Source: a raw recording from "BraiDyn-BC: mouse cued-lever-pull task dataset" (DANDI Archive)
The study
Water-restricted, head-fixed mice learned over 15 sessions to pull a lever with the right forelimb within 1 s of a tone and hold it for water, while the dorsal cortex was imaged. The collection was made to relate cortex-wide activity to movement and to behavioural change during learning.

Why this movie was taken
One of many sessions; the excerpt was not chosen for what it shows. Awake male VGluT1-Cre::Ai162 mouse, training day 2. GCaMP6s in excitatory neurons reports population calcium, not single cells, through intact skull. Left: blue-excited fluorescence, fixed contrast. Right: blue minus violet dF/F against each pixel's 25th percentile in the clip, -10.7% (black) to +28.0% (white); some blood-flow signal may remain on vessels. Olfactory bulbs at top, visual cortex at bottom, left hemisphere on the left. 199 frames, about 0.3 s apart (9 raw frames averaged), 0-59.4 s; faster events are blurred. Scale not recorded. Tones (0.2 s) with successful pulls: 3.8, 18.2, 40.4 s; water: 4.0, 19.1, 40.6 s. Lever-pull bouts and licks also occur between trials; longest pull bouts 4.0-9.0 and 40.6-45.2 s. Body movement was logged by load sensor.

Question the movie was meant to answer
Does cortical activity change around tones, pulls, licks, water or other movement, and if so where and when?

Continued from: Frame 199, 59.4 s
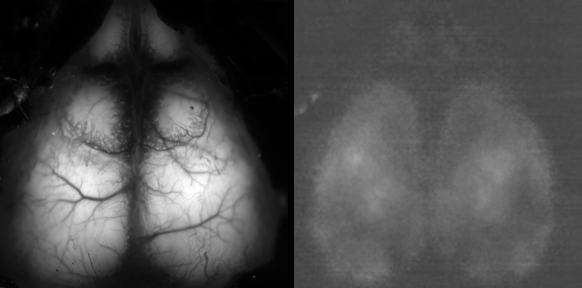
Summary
Excitatory neurons in the dorsal cortex share thalamic, callosal and long-range input, and GCaMP6s reports their pooled calcium. Across the minute, both hemispheres swung repeatedly between broad activity and quiet, with main troughs near 3.6, 11.7, 14.7, 18.6, 26, 29.4, 32.1, 38.7, 50.4, 53.7 and 58.2 s. These cycles were closely tied to behaviour: 13 of 15 pull bouts, most of them uncued and joined by licks, began as the cortex rose. Average cortical activity followed the load sensor (r = 0.87 in 2 s steps), and the two stillest periods (2–4 and 38–40 s) contained deep troughs. Frontal, probably motor, cortex reached half its rise about 0.24 s before paired central, probably limb and trunk somatosensory, fields in 12 of 13 restarts. Two other sessions of this mouse showed a similar lag; one other mouse hardly did. Central fields often outlasted frontal activity, as at 20–24 and 34–37 s. Motor drive, sensory feedback and arousal probably combine. Blood may contribute: in other mice, a calcium-insensitive protein shows blood-related changes comparable in size to activity sensors [PMC12119086].

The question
Yes for movement, unresolved for tone and reward. Activity rose broadly within about 0.4 s of pull onset, in cued and uncued bouts alike, first in frontal and far-lateral cortex, then in somatosensory cortex; visual cortex rose less and the olfactory bulbs not consistently. Pulls and licks usually began together, so their parts cannot be separated, though the cortex fell quiet at 32 s despite logged spout contact. At the second trial activity went on falling for 0.4 s after the tone and rose only around the pull, 0.9 s after it; in the others the pull followed within 0.2 s. No distinct tone response was isolated, but a small one would be missed. Water came with the pull and licks. Responses were bilateral. Right somatosensory cortex led in the long bouts, while left anterolateral, probably forelimb, cortex led after short pulls at 14.9 and 46.9 s.

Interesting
1. Frontal cortex was active for over a second in an almost still mouse, with central somatosensory fields silenced (39.3–40.5 s). One lick came just before (38.9 s), but no pull until 40.6 s. This could be preparation or arousal; in trained mice, movement-free delay activity is confined to a small frontal region [PMC8285666]. The split is clear, its cause uncertain, and blood absorption may deepen the dip. Collect quiet pre-tone periods, film face and limbs, and compare calcium-insensitive GFP mice.

2. Visual cortex surged at 17.1–17.7 and 24.6–24.9 s with no pull or lick logged, just before frontal and somatosensory shutdown, joined by the bulbs the second time. This could mark an arousal or sniffing transition. I am moderately sure it recurs, but visual cortex also fell with the rest (57.6 s). Record pupil, eye movement and respiration, and repeat in darkness.

3. Central fields gained and lost activity in parts: the right core quieted before its ring (14.4 and near 57 s), and left anterolateral cortex peaked 0.6–1 s after short pulls (15.9 and 48.0 s). Neighbouring body-part maps may be driven separately, the left by the right forelimb. Confidence is low to moderate. Map limbs and trunk by touch in the same mouse, then track each limb on video.

